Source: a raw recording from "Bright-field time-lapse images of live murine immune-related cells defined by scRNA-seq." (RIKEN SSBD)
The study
Single live mouse cells were filmed in bright field, then isolated by an automated cell picker and profiled by single-cell RNA sequencing, which gave each cell its type. One set covers three cell lines (T cell, leukemia, hematopoietic progenitor), the other primary blood CD4+ T, CD8+ T and B cells.

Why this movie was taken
It is one recording of many in a collection pairing live-cell images with sequencing-defined types, not chosen for an event. This cell was typed as T cell line; the three lines were apparently imaged as a mixture (inferred from the file name). Single greyscale panel, transmitted light, one focal plane, Nikon Ti2-E, 20x objective. There is no reporter; brightness is optical contrast and depends on focus. 30 frames, 1 min apart, 0 to 29 min. The field is 32 x 32 µm, enlarged 4x from 100 x 100 pixels (0.08 µm per pixel as shown), so fine detail is interpolated. Contrast is fixed; no frames were dropped or averaged. The crop appears re-centred on the cell, so travel cannot be read. No treatment is recorded; medium, temperature and substrate are unknown.

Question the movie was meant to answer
What do the outline, size and internal bright-field texture of this cell look like from minute to minute, and do they change over 29 min?

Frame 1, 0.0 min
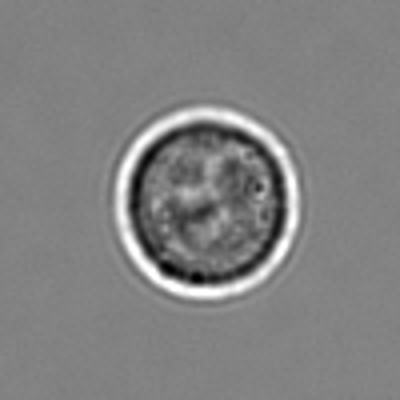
A single mouse T-line cell sits alone, rounded and unpolarised, with an intact boundary. Its nearly circular outline is about 12–14 µm across, depending on where in the edge fringe the membrane lies. That is larger than a resting blood T cell, usually 6–8 µm, and fits a cycling line that keeps making ribosomes, membrane and DNA. In lymphocytes generally, a cortex of actin and myosin under the membrane holds the unattached cell in a sphere, while ion pumps set its volume. To crawl, the cell would have to break this symmetry with a protruding front and a trailing uropod. Neither is visible here, nor are blebs.

Lymphoid cells typically have a large nucleus and a thin shell of cytoplasm. The broad mottled patches in the middle are probably chromatin and nucleoli, although no nuclear envelope can be traced, so an early mitotic stage cannot be excluded. The small, sharp grains near the periphery, clustered on one flank, are probably vesicles, lipid droplets or mitochondria. Two dense spots at the cortex could be granules or small surface folds.

With no stimulus recorded, the next 29 minutes test how steadily this cell holds its shape, volume and internal organisation. The smooth outline and textured interior suggest a living cell.

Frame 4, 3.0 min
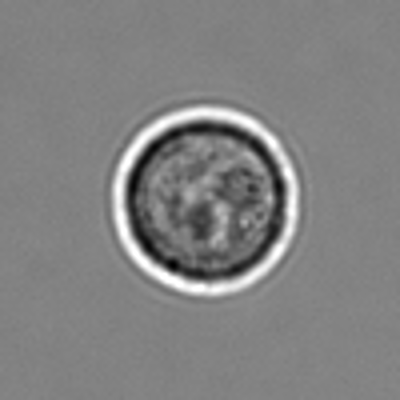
The cell holds its volume and rounded shape while its contents keep moving. Over three minutes its diameter stays close to 13 µm and its outline stays smooth, with no bleb or leading edge, so ion balance and cortical tension are probably steady.

Most of the movement comes in the first minute, when two grains on the granular flank swing together by about 13° around the cell centre and the broad mottled texture follows by about 10°. The cell, or much of its contents, has probably made a small partial turn; in the next two minutes little further rotation is seen. Organelles of this kind also jostle in the cytoplasm, with occasional motor-driven runs along microtubules, but one-minute sampling cannot separate these motions.

The broad dense patch near the centre persists while changing from an oblique band to a more compact mass. If it is nucleolus or chromatin, the nucleus may be rotating or tilting slightly, though a small focus shift could do the same. It has not resolved into chromosomes or a metaphase plate. Of the two dense cortical spots, one remains distinct at almost its starting place and the other has faded, which fits a small surface fold or a granule leaving focus.

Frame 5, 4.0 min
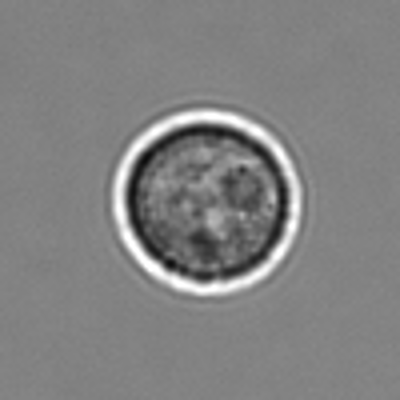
The cell's interior rearranges while its surface holds still. The dense mass near the centre now lies about 2 µm closer to the cortex, if it is the same body, yet the dense cortical spot has hardly moved and the granular flank keeps its place. A whole-cell turn within the image plane would have carried all three together, so this looks like internal motion.

If the mass is nucleolus or chromatin, the nucleus has probably rotated or tilted, as nuclei can when microtubule motors pull on them. Alternatively, one body left focus as another entered, and one-minute sampling cannot decide. Its new position near the cell edge weakens the nuclear reading somewhat, though a lymphoid nucleus can nearly fill the cell.

On the granular flank, several dark grains fade and one stands out, as expected for organelles jostling through a thin focal plane. The outline stays round, with no bleb, protrusion or metaphase plate.

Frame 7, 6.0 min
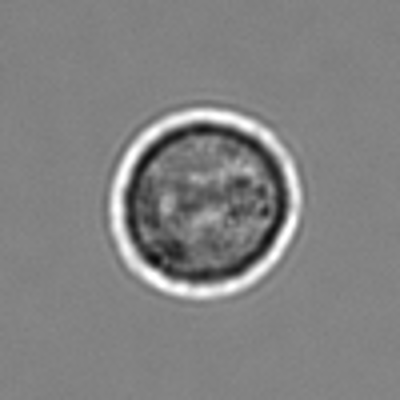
The cell's surface and contents now turn together, so the whole cell is probably rotating slightly within the focal plane. The mottled interior swings by roughly 19° about the cell centre over two minutes, most of it in the first, and the grains, the deep mass and the dense cortical spot all move in that same sense. The turn is not rigid: the mass travels about 2 µm, but the spot only about 1 µm, or 11° along the edge. That mismatch suggests some tilt, or nucleus and organelles slipping relative to the cortex. The sense matches the small turn of the first minute.

A loosely attached round cell can be turned by convection or by weak cortical contractions, and these frames cannot separate the two. On the granular flank, a broad dense patch gives way to several distinct grains, probably vesicles or lipid droplets coming into focus.

The cell keeps its size, but by 6 min its edge is slightly flattened next to the granular flank. This could be a local change in cortical tension, but one frame is not enough to call it polarisation.

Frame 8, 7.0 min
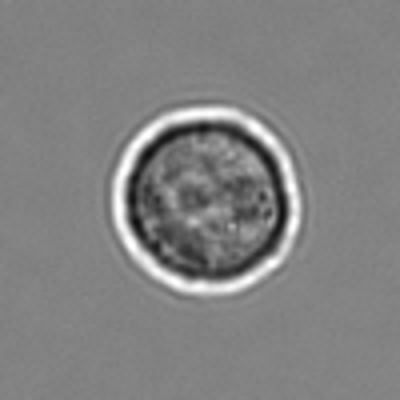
The cell's cortex is slightly uneven now, but the cell is not polarising. Its volume is unchanged, and the flattening near the granular flank has become shallow facets and a faint dent along the lower edge. Small, shifting differences in actomyosin tension could produce this, as could surface folds passing through focus. No bleb or leading edge forms.

Two grains on the granular flank shift together by roughly half a micrometre and stay close to the same distance apart, so at least this pair can probably be followed across one minute. If the cortical spot on the opposite flank is the same body, it has moved in the opposite direction, which is the same rotational sense about the cell centre. The broad texture follows by only about 4°, so the turn seen by 6 min probably continues, but slowly.

Rotation alone does not readily explain the deep mass beside that spot, which spreads from a compact clump into a broad, fainter patch. Organelles may be dispersing there, or a tilted nucleus may be presenting another face. A separate rounded density near the centre could be a nucleolus, but no chromosome plate appears.

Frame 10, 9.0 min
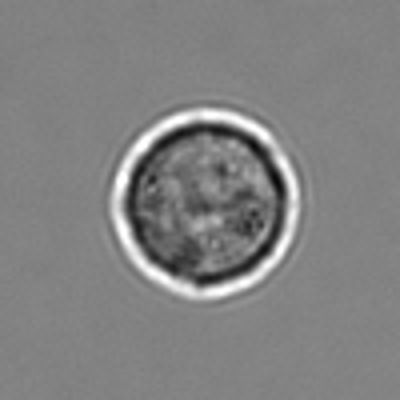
The whole cell probably turns further, now clearly within the focal plane. The grains of the granular flank and a dense spot on the opposite flank move in opposite directions, each by roughly 1.5 µm over two minutes. That is the same rotational sense about the cell centre, a turn of perhaps 15°. Organelles jostling independently would be unlikely to stay this coordinated, and neither a focus change nor re-centring produces rotation.

The turn is not perfectly rigid. The grains gather into a tighter cluster slightly farther from the cortex, so some tilt or local organelle movement is probably added. The deep mass barely follows, and by 9 min it is compact again, which weakens the 7 min suggestion that organelles were dispersing there.

The cortex keeps the cell round at constant size. A small notch beside the deep mass is sharper at 9 min but has not travelled with the grains, so it is probably a local fold or tension difference rather than a fixed surface mark. No protrusion or cleavage furrow develops.

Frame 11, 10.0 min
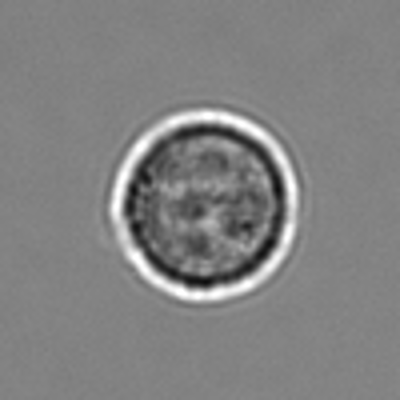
The in-plane turn seen by 9 min does not clearly continue; the cell now seems to tilt or rearrange internally. The dense spot reaches the cortex with almost no further movement around the cell centre, while the opposite grains shift inward by about 1 µm and merge into one main dense grain. If these are the same bodies, their shared direction fits a roll through the focal plane, which would expose different organelles. The deep mass instead moves away from the cortex and fades, so a single rigid roll is probably not the whole explanation, and a small focus change could add to the altered texture.

Several dense beads now line the cortex beside the spot. They could be small membrane folds or organelles just beneath the membrane. The notch beside the deep mass largely smooths out within a minute, supporting a transient fold or tension difference. The cell stays round at constant size, with no leading edge, furrow or chromosome plate.

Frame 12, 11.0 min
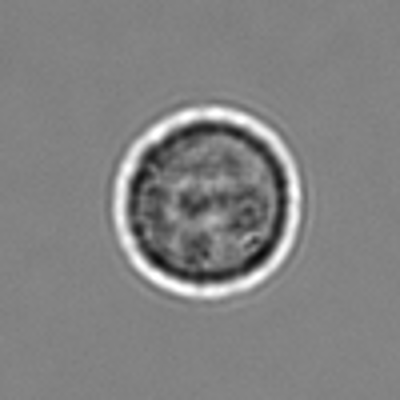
The cell's organelles rearrange again without a clear whole-cell turn. The dense grain that dominated the granular flank gives way to a loose ring of small grains and a tight pair nearer the cortex, over 1 µm away. The merging described at 10 min was therefore probably overlap in projection, not fusion. One frame cannot show whether the pair moved outward or entered focus, and the ring need not be a single vesicle.

The deep mass at the lower edge moves a little toward the cortex again and now contains small grains, which favours clustered organelles over nucleolus or chromatin there. The central density becomes darker and lobed. Mouse nuclei typically hold several nucleoli and heterochromatin clumps, so a slight tilt or focus shift could reveal more of them; its irregular form is not a metaphase plate.

Most cortical beads fade while one remains almost in place, and a shallow dent appears near the upper beads. Brief surface folds or local tension changes could explain this. Cell size holds, with no protrusion.

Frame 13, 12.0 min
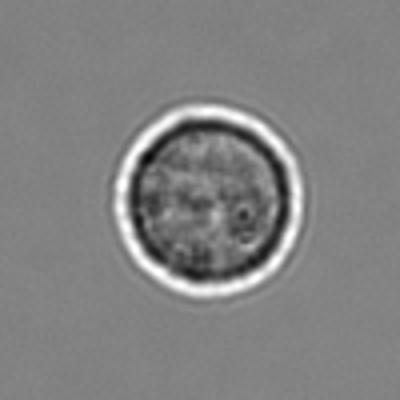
A partial turn of the cell probably combines with organelle shifts again. On the granular flank, one dense grain and the tight pair beside it each move about 0.6 µm, while the persisting cortical bead on the opposite flank, if it is the same one, shifts a similar distance the other way. That fits a few degrees of in-plane rotation. The deep mass does not fit: it moves outward toward the cortex, so tilt, focus change or organelle slippage must contribute.

The dense grain now stands alone in a pale halo and was already inside the loose ring at 11 min. That ring was therefore probably partly the optical halo of one refractile body, such as a lipid droplet or granule, overlapping its neighbours. The central density fades and loses its lobes, so its sharper form was probably a passing view, not chromatin condensing.

The dent near the upper beads softens, and a shallow kink appears near the deep mass, again suggesting brief cortical folds or tension differences. Cell size holds, with no protrusion.

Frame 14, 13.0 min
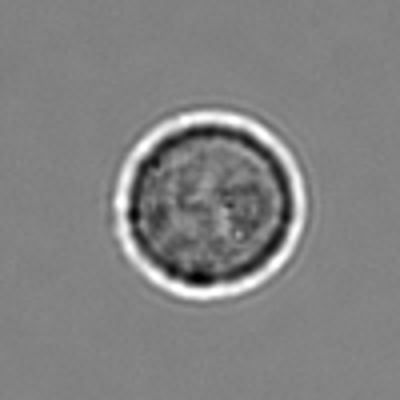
The cell's contents now turn back, opposite in sense to the turns seen so far, while its surface stays largely in place. The mottled interior swings by about 12° within a minute, but the dense bead on the upper flank barely moves around the cell centre, so contents and cortex are not turning as one rigid body. Slippage of organelles and nucleus past the cortex could do this, as could tilt. A steady outside current would not readily reverse the motion.

The mass that has been edging outward since 11 min is no longer separate; a dense patch, with a smaller bead beside it, now lies at the membrane where it was heading. That fits organelles pressed against the cortex or carried there. Fusion or secretion cannot be inferred, and a surface fold entering focus could look the same.

On the granular flank, the isolated grain leaves its place. It is probably the smaller dense grain about 1.5 µm away, and the tight pair beside it is probably the bright-centred body. Matched this way, both make the turn and also shift inward by a similar amount, as tilt would allow.

The bead on the flank opposite the grains sharpens beside a slight edge irregularity, probably a small fold. Cell size holds, and no bleb, leading edge or furrow forms.

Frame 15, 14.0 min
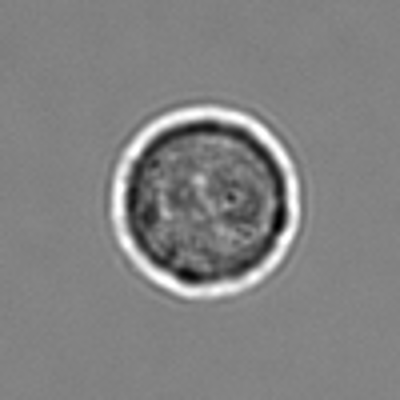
The cell keeps its volume while dense material appears at a second cortical site and some peripheral bodies separate from the membrane. The bead on the upper flank opposite the grains now lies about half a micrometre farther in, clear of the edge. The small bead beside the lower patch may have done the same. If so, both are probably organelles beneath the membrane rather than surface folds. A tilt or focus change could make them look deeper, but the lower patch stays at the cortex.

On the granular flank, a thick dense patch forms at the membrane beside a shallow dent, and the lower edge next to the older patch flattens. Local cortical folding or tension could explain both, as could organelles pressed outward.

The smaller dense grain persists with a pale halo, about 0.6 µm from its 13 min position, while the bright-centred body gives way to small dark grains. This modestly favours the dense grain as the isolated one seen at 12 min. No protrusion or furrow forms.

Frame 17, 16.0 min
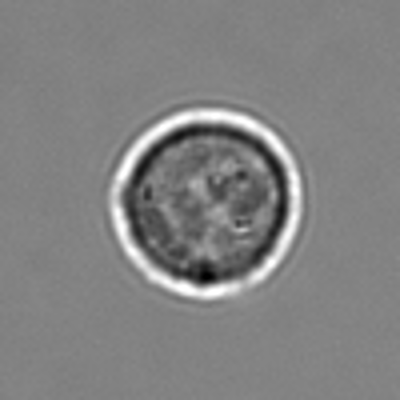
The cell turns again within the focal plane, in the reversed sense that began by 13 min. The broad texture swings by about 13° over two minutes, mostly in the second, and the lower cortical patch keeps pace, moving about 1.3 µm along the membrane. This time the cell body and that part of the cortex may be turning together.

The small grains go farther. The dense grain moves about 2 µm and the inner bead on the opposite flank about 2.5 µm the other way, each swinging through perhaps 30° in the same rotational sense. Tilt could add this, since bodies at different depths shift by different amounts, or these organelles may move through the cytoplasm on their own; the grain also moves outward. The bead's travel with the contents supports the 14 min view that it is an organelle beneath the membrane.

The thick cortical patch beside the granular flank shifts slightly the same way, then fades, which suits a transient fold or a body leaving focus. A refractile pair sharpens on that flank, probably entering focus. Shallow edge irregularities come and go, but cell size holds, without a leading edge, furrow or chromosome plate.

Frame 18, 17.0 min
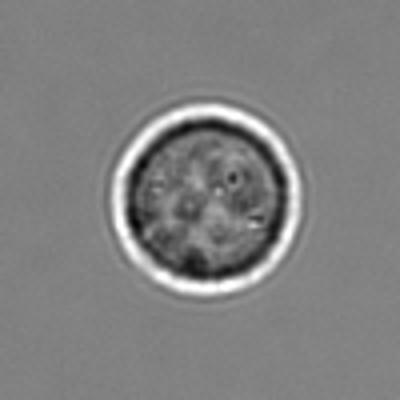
The cell's contents keep moving, but the in-plane turn seen by 16 min breaks up. Relative to the cell centre, the dense grain moves almost straight inward by about 0.7 µm with almost no turning, while the refractile pair on the same flank moves outward by about 1 µm. The bead on the opposite flank also appears to move inward, if the faint banded body there is the same one. Bodies above and below a tilted rotation axis can cross in opposite directions, so rolling through the focal plane is plausible; separate organelle movement would look much the same.

The lower cortical patch slides back along the membrane by about 12°, undoing most of its previous advance, as it broadens, fades and reaches farther inward. That leans toward organelles clustered beneath the cortex rather than only a surface fold, though focus may contribute.

The outline becomes smoother at constant size, losing the slight irregularities beside the bead and lower patch, as expected if tension removes brief folds. A rounded density with a pale middle appears near the centre, possibly a nucleolus, but no chromosome plate is visible.

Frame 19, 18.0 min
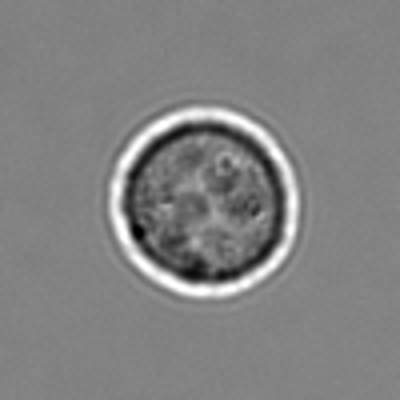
The cell's small organelles keep moving while the broad texture of its interior stays almost still, so this is probably not a turn of the whole cell. The dense grain moves about 1.4 µm, swinging roughly 20° about the cell centre and outward. The refractile pair follows in the same sense by about 10°. The banded body on the opposite flank moves over 1 µm, but mostly inward and only about 5° around. The mottled background, by contrast, shows no clear rotation. Bodies lying above or below the focal plane could be shifted this way by a tilt, and organelles moving through the cytoplasm past a nearly stationary nucleus would look similar.

The lower cortical patch hardly moves around the edge, in keeping with the still background.

A compact, very dense spot appears at the cortex below the banded body, where the edge was already thickened. It could be a small membrane fold or a granule entering focus. The central density broadens and its pale middle fades, which weakens the case for a distinct nucleolus there. Cell size holds, without bleb, leading edge or chromosome plate.

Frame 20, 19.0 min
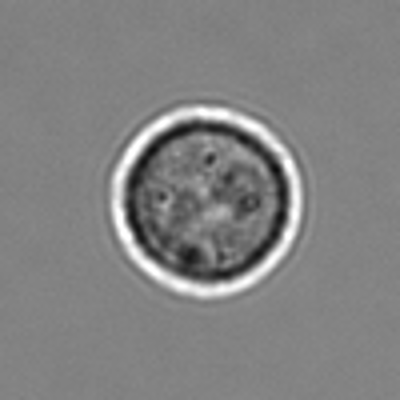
The cell's contents now seem to tilt through the focal plane instead of continuing the in-plane turn. Relative to the outline, the refractile pair, the banded body (if it is the small grain now in that place) and the lower dense patch all shift away from the lower cortex, by about 0.5–1.2 µm. A turn in the plane would carry bodies on opposite flanks in opposite directions, so a roll, or a drift of the contents within the cortex, fits better. The dense grain moves farther, about 1.5 µm, mostly around the cell centre if correctly matched, so the motion is not rigid.

The lower patch now lies clear of the membrane, which strengthens the view that it is clustered organelles beneath the cortex, though a roll could also expose a surface feature. The compact cortical spot vanishes within a minute, as a brief fold or a granule leaving focus would. The pair resembles a ring, probably a focus effect. Cell size holds, with no protrusion, furrow or chromosome plate.

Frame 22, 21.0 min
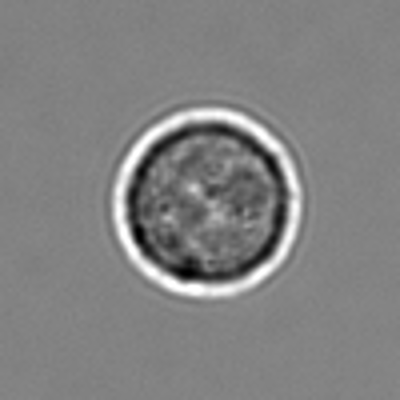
The cell's contents reverse the shift seen at 19 min, so the cell is probably rocking back and forth rather than rolling steadily. The small grain opposite the refractile pair moves about 0.3–0.4 µm toward the lower cortex in each of the two minutes. The dense grain and lower patch end roughly 0.7–1.2 µm farther the same way, while the outline hardly moves. Bodies on both flanks share this direction, which fits tilt through the focal plane or drift of the contents within the cortex better than an in-plane turn. The broad texture shifts much less than the grains, so part of their movement may be their own.

The dense grain fades to a faint ring and the pair breaks into small, uneven grains, as expected if they leave focus. The lower patch rejoins the cortex, so its separation at 19 min was temporary. A compact cortical spot also appears below the small grain, near where one vanished by 19 min; tilt may have returned it to view, but a new fold is possible.

A shallow dent with a denser stretch of cortex beside it forms above the pair. Cell size holds, without a bleb, leading edge or chromosome plate.

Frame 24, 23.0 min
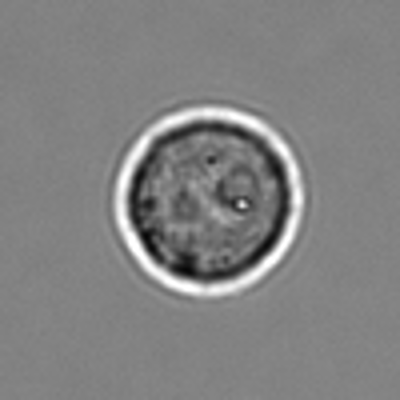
The cell's contents shift together toward the flank carrying the small grain, then move less uniformly. By 22 min that grain, the dense grain and the refractile pair all move that way by about 0.5–1 µm, while the lower patch stays at the cortex. This continues the rocking but along a different direction, and tilt or drift of the contents still fits. In the next minute the small grain reaches the cortex, the dense grain moves about 0.9 µm toward the upper cortex, and the pair nearly stops, so organelles probably also move independently.

The pair becomes one bright, dark-rimmed body. A lipid droplet or granule acting as a lens near focus could look like this, so fusion need not be involved. Beside it, the broad patch resolves into a rounded, dark-rimmed body about 3 µm wide, perhaps a large nucleolus or a vacuole; without a visible nuclear envelope neither is certain.

The compact cortical spot gives way to a longer dense stretch, suggesting folding or organelles pressed outward. The dent above the pair smooths, and cell size holds without protrusion or furrow.

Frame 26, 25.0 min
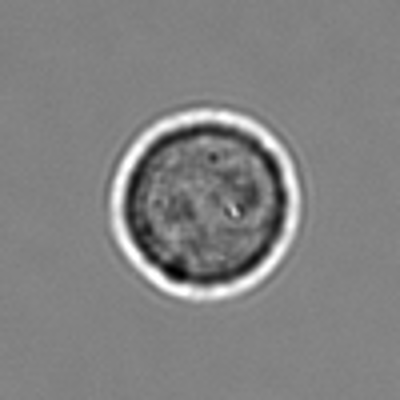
The cell probably makes a small in-plane turn while its contents also tilt through focus. Relative to the cell centre, the dense grain, the refractile body and the lower cortical patch end about 0.4–0.7 µm away in the same rotational sense, a turn of only several degrees. The patch no longer lags clearly, so cortex and contents may be moving together this time. The dense grain is absent at 24 min but back near its old place at 25 min, as a granule crossing the focal plane would be. The small grain opposite stays at the cortex, then a fainter grain lies about 1 µm inward, though it may be a different body.

The rounded body beside the refractile one loses its rim and becomes an irregular dark patch, which weakens the 23 min reading of a discrete vacuole or nucleolus; overlapping material passing through focus would suffice. The longer dense cortical stretch thins, a pale gap beside the lower patch comes and goes, and a shallow dent forms on the upper flank, all consistent with brief folds. Cell size holds, without a bleb, leading edge or chromosome plate.

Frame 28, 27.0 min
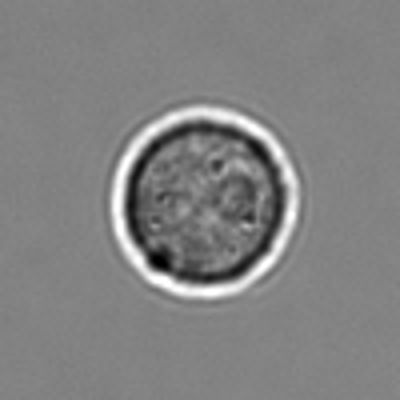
The cell's contents probably turn a little farther in the focal plane, mostly in the second minute, when the broad texture swings by about 14°. The dense grain, the refractile body and the lower cortical patch all swing in the same sense about the cell centre, by roughly 8–14° over two minutes. The turn is not rigid, because the grain also moves inward and the refractile body outward.

The cortex does not all turn this way. On the flank near the dense grain, a denser, slightly faceted stretch of the edge slides the other way around the cell, by about 15°. A fold travelling along the surface, perhaps driven by a moving zone of cortical contraction, could do this; an oblique ridge tilting through the focal plane would look similar. The lower patch broadens, then becomes compact, and a small edge kink stays beside it. Organelles held against the cortex or a surface fold could explain this.

The rounded, dark-rimmed body returns at 26 min and remains traceable at 27 min with the refractile body at its margin. The 25 min doubt about a discrete structure was therefore probably too strong, although nucleolus, vacuole and overlapping material remain possible. Cell size holds, with no bleb, leading edge or chromosome plate.

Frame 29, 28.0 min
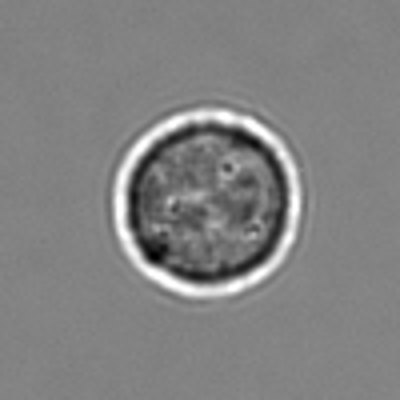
The cell probably continues the slow in-plane turn into this minute, but parts of both contents and surface move against it. About the cell centre, the dense grain, the refractile body and the lower cortical patch all swing in the same sense by roughly 8–12°. The refractile body also shifts outward, as tilt would allow. The denser stretch of edge near the dense grain instead slides about 8–10° the other way, so the cortex is not turning as one piece. A travelling fold or a tilting ridge could each do this.

On the opposite flank, two small grains, if correctly matched, stay close together yet move about 1 µm inward and toward the lower edge, against the turn. Their bright halos switch sides, suggesting a change in depth. A roll could carry bodies at different depths this way, as could organelle movement within the cytoplasm.

The rounded body's rim breaks into separate dark patches and the refractile body no longer sits on it, so a nucleolus or vacuole remains unproven. The lower patch spreads inward with a small bead, favouring organelles against the cortex. The outline keeps its shallow irregularities at constant size, with no bleb, leading edge or chromosome plate.

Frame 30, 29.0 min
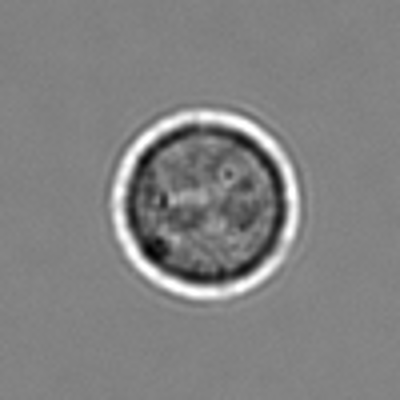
The cell probably keeps turning slightly in the focal plane while its contents also rock through focus. Relative to the cell centre, the dense grain and lower cortical patch swing a few degrees in the same sense as at 28 min. On the opposite flank, the inner small grain, if correctly matched, moves about 1 µm outward and now with the turn, nearly undoing its previous step. The contrary motion at 28 min was therefore temporary, which suits rocking better than sustained transport. Its neighbour is no longer distinct, and the refractile body disappears as a bright-dark pair, probably leaving focus.

The lower patch bulges farther inward and shows a separate bead, as clustered organelles against the cortex would, while the kink beside it smooths.

Over 29 minutes the cell holds its volume and rounded shape, with only brief surface irregularities, while its visible contents repeatedly shift. No bleb, leading edge, chromosome plate or furrow appears, so there is no visible sign of crawling, division or death.

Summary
This rounded T-line cell kept its shape and projected size for 29 min while its contents repeatedly moved. In suspended fibroblasts, actomyosin cortical tension balances osmotic pressure to keep the cell round, and myosin also drives small shape fluctuations (PMC4275901); lymphocytes probably work similarly. The outline stayed about 13 µm across, varying by under 2%, which fits a cycling lymphoid line. Dents or notches (9–12, 21–25 min) usually smoothed within a few minutes, probably small folds or tension differences.

The interior shifted more. Its texture turned in steps in one sense until about 12 min, most clearly at 0–1, 4–6 and 8–9 min, turned back by roughly 25° from 12 to 16 min, then mainly rocked or tilted, and from 22 to 29 min turned again in the first sense. Small grains often moved farther than the texture around them. Late in the movie one stretch of cortex slid against the turn. Thermal jostling, motor transport, passive rolling and focus shifts could all contribute; one-minute, single-plane sampling cannot separate them. Nuclear structure stayed unresolved, and no crawling, division or death was visible.

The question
The movie answers it clearly for outline and size, but only partly for texture. The outline is nearly circular and its diameter essentially constant, with only shallow, mostly short-lived irregularities. Texture changes every few minutes: grains cluster on one flank at 9 min, a dense grain stands apart at 14 min, is only a faint ring at 21 min, and is sharp again at 29 min. These changes show no steady trend toward condensation, vacuolation or clearing. They come from some mix of rotation, tilt, organelle movement and focus. Thickness, and therefore true volume, was not measured. This calm outline is not shared by every cell of the line: of three other T-line recordings, one cell also stays round with shifting contents, while two repeatedly form lobes, ruffles or protrusions.

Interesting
1. The contents turn back and forth. Net rotation is perhaps 50° by 12 min, about 25° back by 16 min, and about 30° in the first sense again from 22 to 29 min. Reversal makes cortical contractions or irregular flow better candidates than a steady current. Confidence is moderate to good for the reversals, which appear in the whole texture and do not rest on matching grains, and low for the cause. Filming fixed cells or beads alongside, with and without blebbistatin, would test this.

2. Contents and cortex couple variably. From 14 to 21 min the dense grain swings perhaps 75° while the lower cortical patch shows almost no net turn; from 21 to 29 min both swing roughly 30°. Yet from 23 to 28 min a denser stretch of edge near the grain slides about 30° the opposite way, near 0.7 µm per minute. A travelling fold or contraction could do this, as could a ridge tilting through focus. Confidence is good for the opposed movement, low for slippage or a wave. Fast 3D imaging with membrane, actin and nuclear dyes, plus blebbistatin and nocodazole, would separate them.

3. A dense patch recurs at the lower cortex, most clearly from 13 to 29 min. Clustered organelles, perhaps near the centrosome, could make a hidden polarity in a round cell; a surface fold is the alternative. Confidence is low to moderate. Labelling centrosome, lysosomes, mitochondria and membrane would tell.

